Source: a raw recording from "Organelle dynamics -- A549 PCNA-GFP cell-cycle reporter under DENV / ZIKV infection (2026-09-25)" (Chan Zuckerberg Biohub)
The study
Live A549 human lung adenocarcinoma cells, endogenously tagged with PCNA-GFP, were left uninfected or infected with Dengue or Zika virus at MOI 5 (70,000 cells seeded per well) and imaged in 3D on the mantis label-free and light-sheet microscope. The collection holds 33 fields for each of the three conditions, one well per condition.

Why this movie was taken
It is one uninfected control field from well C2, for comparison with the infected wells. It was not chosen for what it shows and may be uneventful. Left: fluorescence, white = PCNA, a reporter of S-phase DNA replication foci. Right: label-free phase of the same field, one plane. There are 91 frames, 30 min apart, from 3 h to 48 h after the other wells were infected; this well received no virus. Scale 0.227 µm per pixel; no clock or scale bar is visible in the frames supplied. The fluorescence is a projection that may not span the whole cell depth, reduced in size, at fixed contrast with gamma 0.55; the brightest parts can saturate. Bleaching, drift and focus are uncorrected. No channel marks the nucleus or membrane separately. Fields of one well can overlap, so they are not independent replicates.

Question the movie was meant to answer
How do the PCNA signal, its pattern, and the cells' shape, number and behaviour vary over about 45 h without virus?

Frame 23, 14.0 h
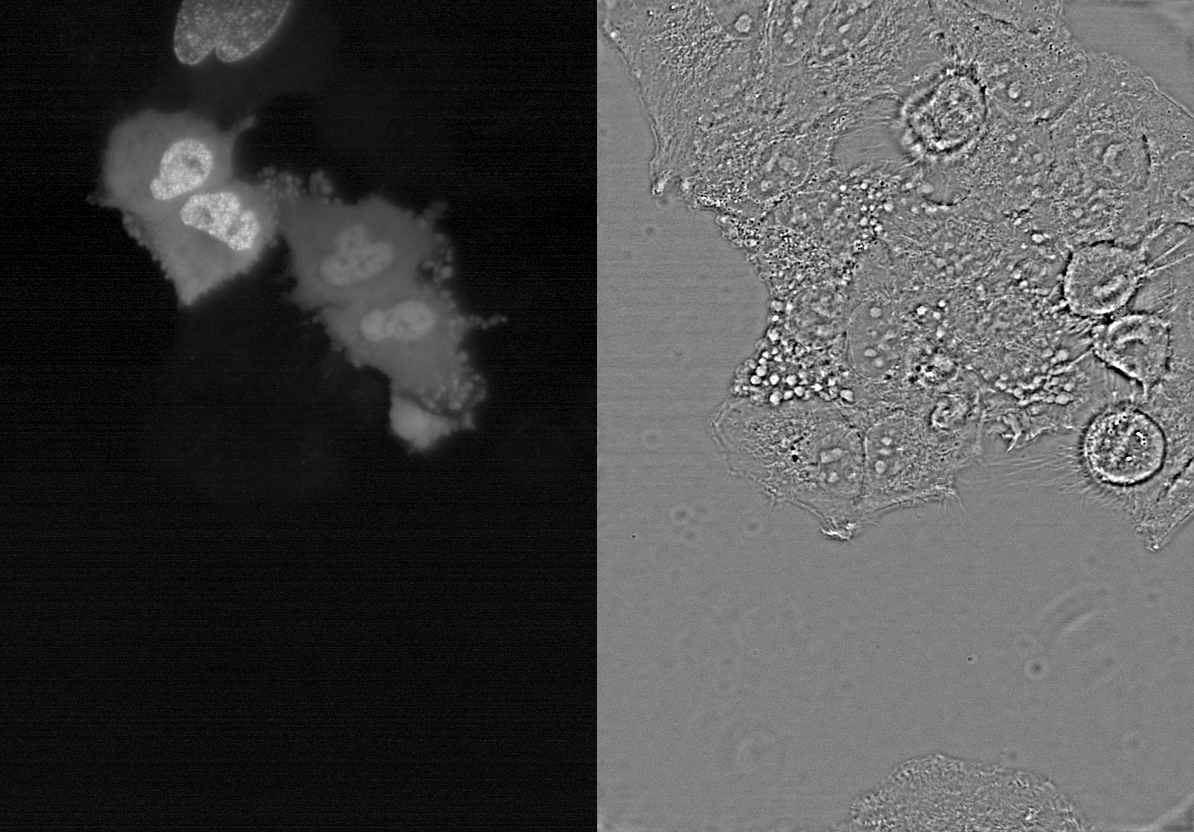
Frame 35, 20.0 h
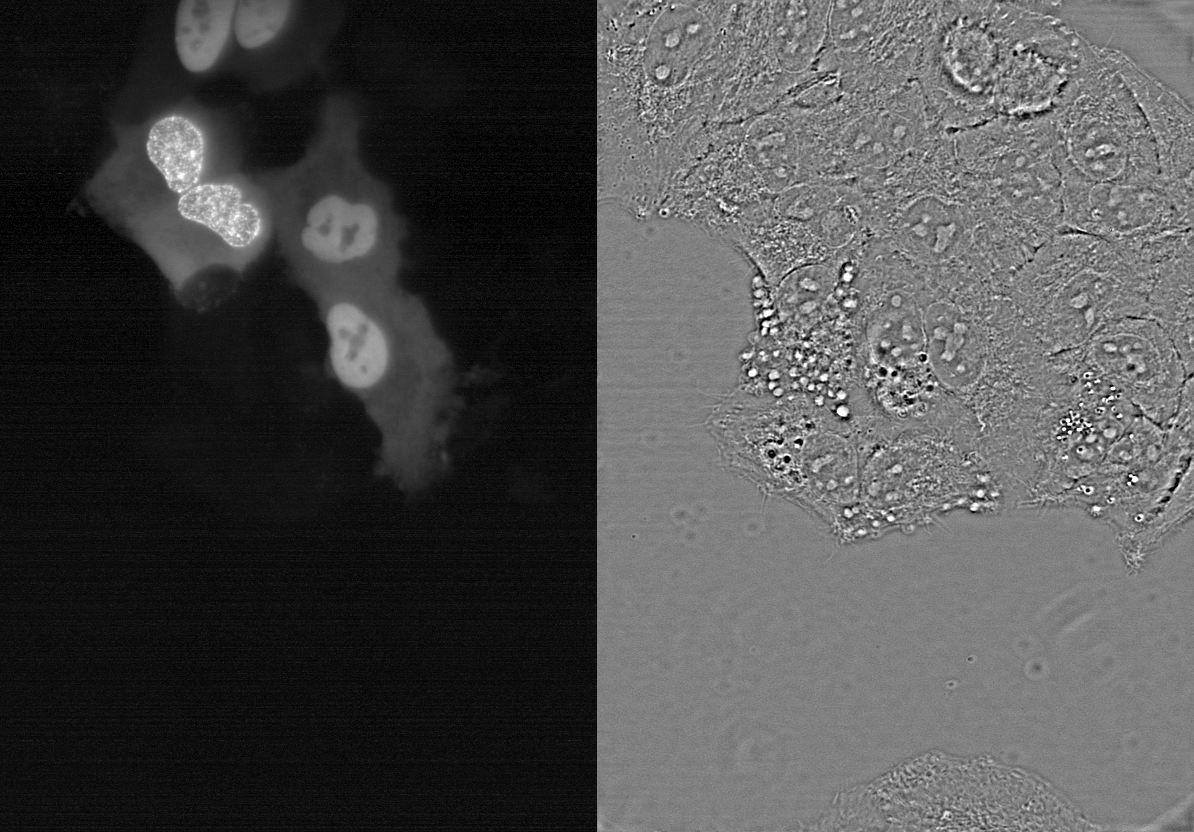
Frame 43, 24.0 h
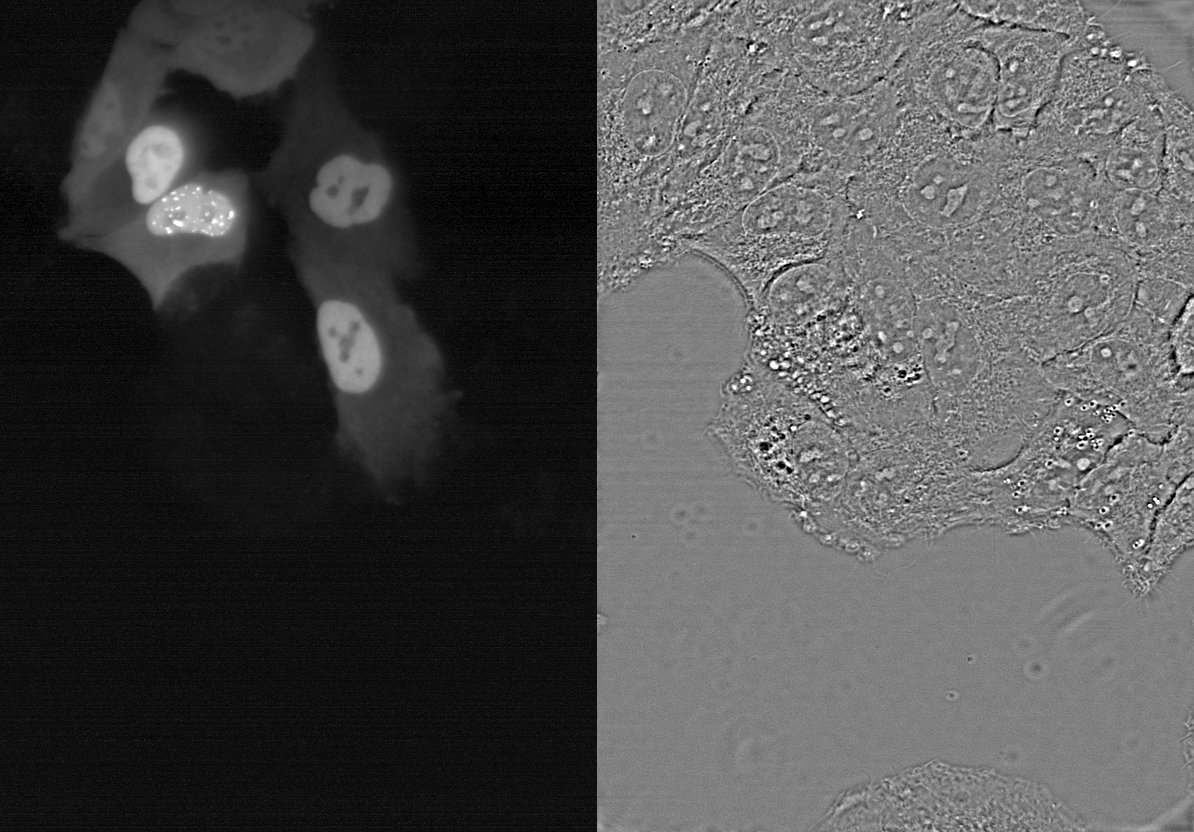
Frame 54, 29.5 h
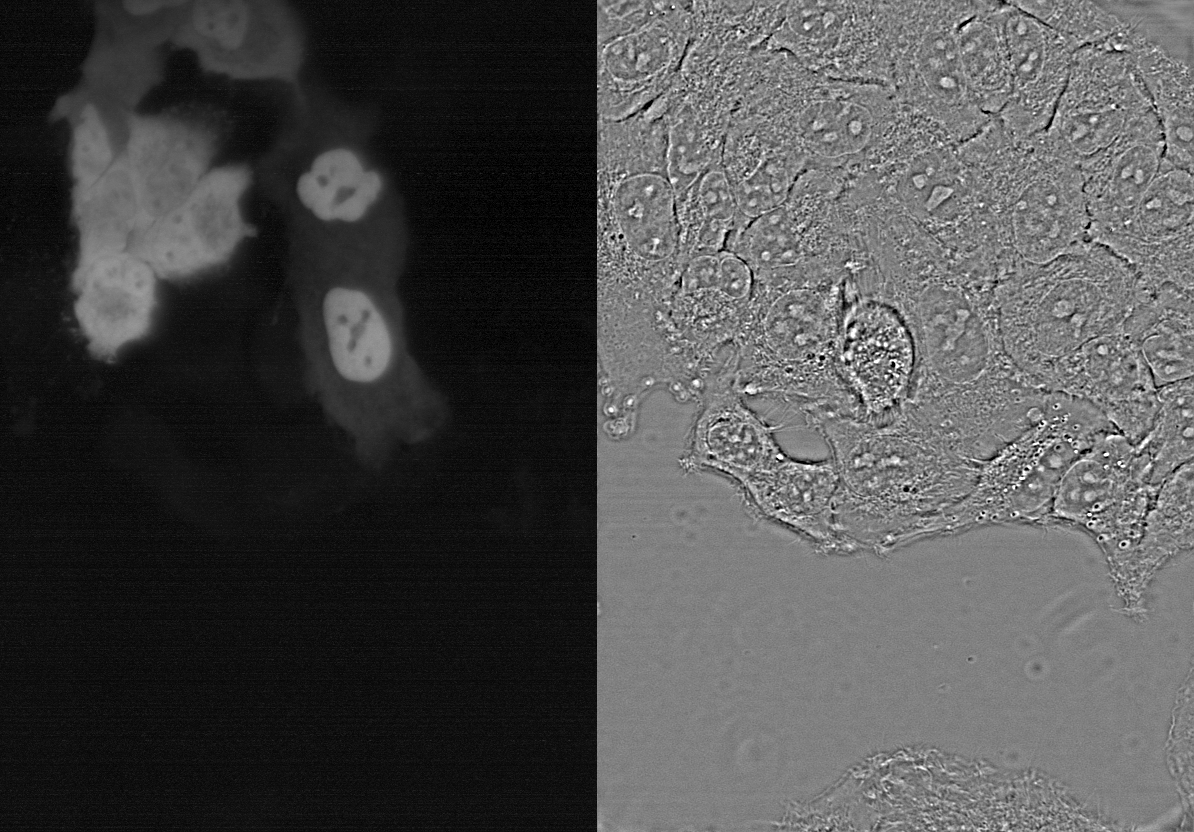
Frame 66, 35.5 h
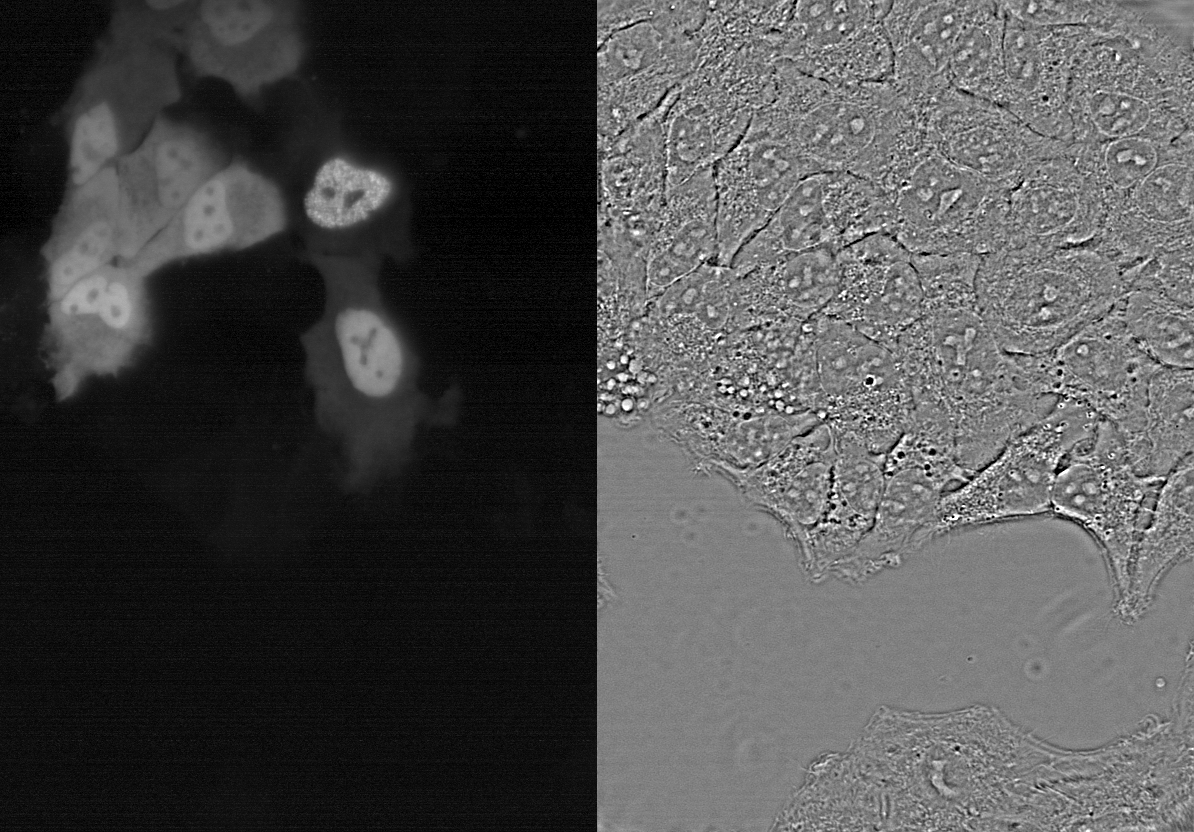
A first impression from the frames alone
Sisters from one mitosis enter S phase about 8.5 h apart. Seen: both sisters stay smooth for many hours, then the upper gains foci at 32 h and the lower at about 40.5 h. The lobed upper nucleus is dimmer in G1 than the smooth oval lower one, yet replicates first. The two other labelled pairs, probably sisters, entered S within half an hour of each other. Inference: unequal p21, cyclin D, or damage inheritance could set the delay. The pair also separates over time while the synchronous pairs stay in contact, so a shared local environment is another possibility.

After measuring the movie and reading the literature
Twin cells start copying DNA hours apart
Two daughters of one uninfected lung cancer cell began copying their DNA 8.5 hours apart; among 14 sister pairs in five fields of the same well the gaps ran from 0 to 14 hours, and unequal waiting times between sisters are already described in print.

The cause of the delay cannot be tested here: no p21, cyclin D1, CDK2 or damage signal exists, and all fields come from one well. What can be tested is whether the delay is there and whether it stands out.

A cell begins replicating its DNA when PCNA, until then smooth in the nucleus, gathers into foci. One mother rounds up at 13.0 h and leaves two daughters by 13.5 h. The upper, lobed nucleus changes abruptly at 32.0 h, its focus index rising from 0.086 to 0.262 in one frame; the lower does so at 40.5 h. The gap is 8.5 h. The projection may miss faint first foci and move an onset by a frame, but it cannot keep one nucleus smooth for 17 frames beside a spotted one.

I scored 13 more pairs in four other fields, followed from division, or from telophase in the first frame for one. Over all 14 pairs gaps run from 0 to 14 h, median 1.5 h; 6 of 14 are at least 2.5 h and 2 of 14 at least 8.5 h. The 14 h pair was confirmed at hand-read positions after automatic tracking failed. As a fraction of G1 the target gap is exceeded in 5 of 14 pairs. Sisters still resemble each other more than shuffled partners.

Some results went against my reading. In absolute hours the target is unusual, with no pair between 4.5 and 8.5 h, so a separate delayed class is not excluded. My first impression that gaps grow with G1 length fails when the extreme pairs are left out.

Contact does not suffice: touching pairs differed by 2.5 and 3 h, while well-separated sisters started together. The two longest gaps are, however, in fairly separated pairs. Lobing fails in one pair, where a fragmented nucleus and its smooth sister began together, though lobed nuclei led in two others. The dimmer sister went first in 6 of 8 clear cases among 10 measured, P 0.29.

The nearest paper opened, also using endogenous PCNA, found that 68% of sisters differed in cyclin D1 kinetics and G1 length despite nearly equal inherited cyclin D1 (PMC5464964). A p21 study found sister G1 lengths correlated at only 0.53, one-daughter arrest in 9 of 64 divisions, and damage foci in one sister alone in 29% of mitoses (PMC5364389). Only the A549 numbers are left as new. The observation is real, its kind is known, and its mechanism here is untested.

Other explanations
1. Contact keeps sisters in step and separation sets the delay (<10%). Against: touching sisters differed by 2.5 h (other4 pair G, 11 um apart) and 3 h (other5 pair O); well-separated sisters entered in the same frame (other5 pair N). For: the target pair, whose nuclei were 36 um apart at frame 50, and the 14 h pair (34 um at frame 28) are among the more separated. Contact was not scored in all 14 pairs.
2. The dimmer sister enters first (about 10%). For: in 10 pairs measured at one frame each, the first entrant was dimmer in 6, brighter in 2, equal within 1% in 2. Against: 6 of 8, sign test P 0.29; total signal lower in the first entrant in only 5 of 10; in pair E it was 36% brighter. The four pairs not measured include three entering in the same frame.
3. Nuclear lobing sets the order (<5%). For: the target's lobed nucleus went first, as did the lobed one in pairs I and J. Against: a fragmented nucleus entered in the same frame as its smooth sister (pair M). Lobing was not scored blind or in all pairs.
4. Identity or tracking swap (<2%): two nuclei always visible, distinct nucleolar patterns.
5. Focus, bleaching, projection or scaling artefact (<2%). The display is a projection that may miss part of the depth, with gamma 0.55 and reduced size; this could hide faint first foci and shift an onset by a frame or so, and it biases brightness ratios. It could not keep one nucleus smooth for 8.5 h (17 frames) while its neighbour in the same image is spotted. No averaging in time was used.
6. Repair foci rather than S phase (<3%): they pass through normal S patterns with rising signal and growing nuclei.
7. Imaging-light damage lengthening one G1 (about 10% as contributor): no unlit control.

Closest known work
PMC5464964 (Zerjatke 2017, opened, matched passages read), nearest: endogenous tagged PCNA as cell-cycle reporter; 68% of sisters developed distinct cyclin D1 kinetics and consequently differed in G1 length, although inherited cyclin D1 was nearly equal (rho=0.92). Same: endogenous PCNA, unequal sister G1. Differs: cell line, cyclin D1 also measured. It argues against unequal cyclin D inheritance.
PMC5364389 (Barr 2017, opened, matched passages read): sister G1 lengths correlated (R=0.53, n=62) but not identical; in 9 of 64 divisions one daughter arrested (G1 >600 min) while the other cycled; a 53BP1 focus in only one sister in 29% of mitoses (41/142), and cells with a focus had longer G1. Differs: non-transformed cells, p21 and damage measured.
PMC6303304 (abstract opening only): sister correlations of cell-cycle duration; not opened.
Left as new: only the A549 numbers from 14 pairs. One A549-specific search found no sister-timing paper, which is a thin search.

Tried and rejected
- Repair foci, tracking swaps, repeated frames and saturation: rejected.
- Contact: counterexamples in both directions.
- Dimmer sister first: 6 of 8 clear cases of 10 measured, not significant.
- Gap grows with G1 length: claimed at first, withdrawn after leave-out.
- Automatic traces partly failed: the 14 h pair jumped to a neighbour after frame 32; the later sisters of pairs G and O gave false rises (0.164 and 0.150) from an adjacent spotted nucleus; pair J failed at frame 81. K, G and O were remeasured with a fixed disc at hand-read positions: later sister of K smooth to frame 56 (0.060), 0.293 at 58; of G 0.049 at frame 40, 0.239 at 42; of O 0.087 at 67, 0.188 at 68.
- Onsets of pairs A, C, F, M and N are by eye only, as is the birth of O (between frames 52 and 54); expect +/-0.5 to 1 h.
- Sister pair B in field 0083 is censored: one sister leaves, the other enters at frame 50. A left-edge pair in other4 (frames 38 and 40) was left out because its birth was not seen. Pairs born late and not yet in S by 48 h were not scored, which biases against long gaps.
- Infected wells were not compared.

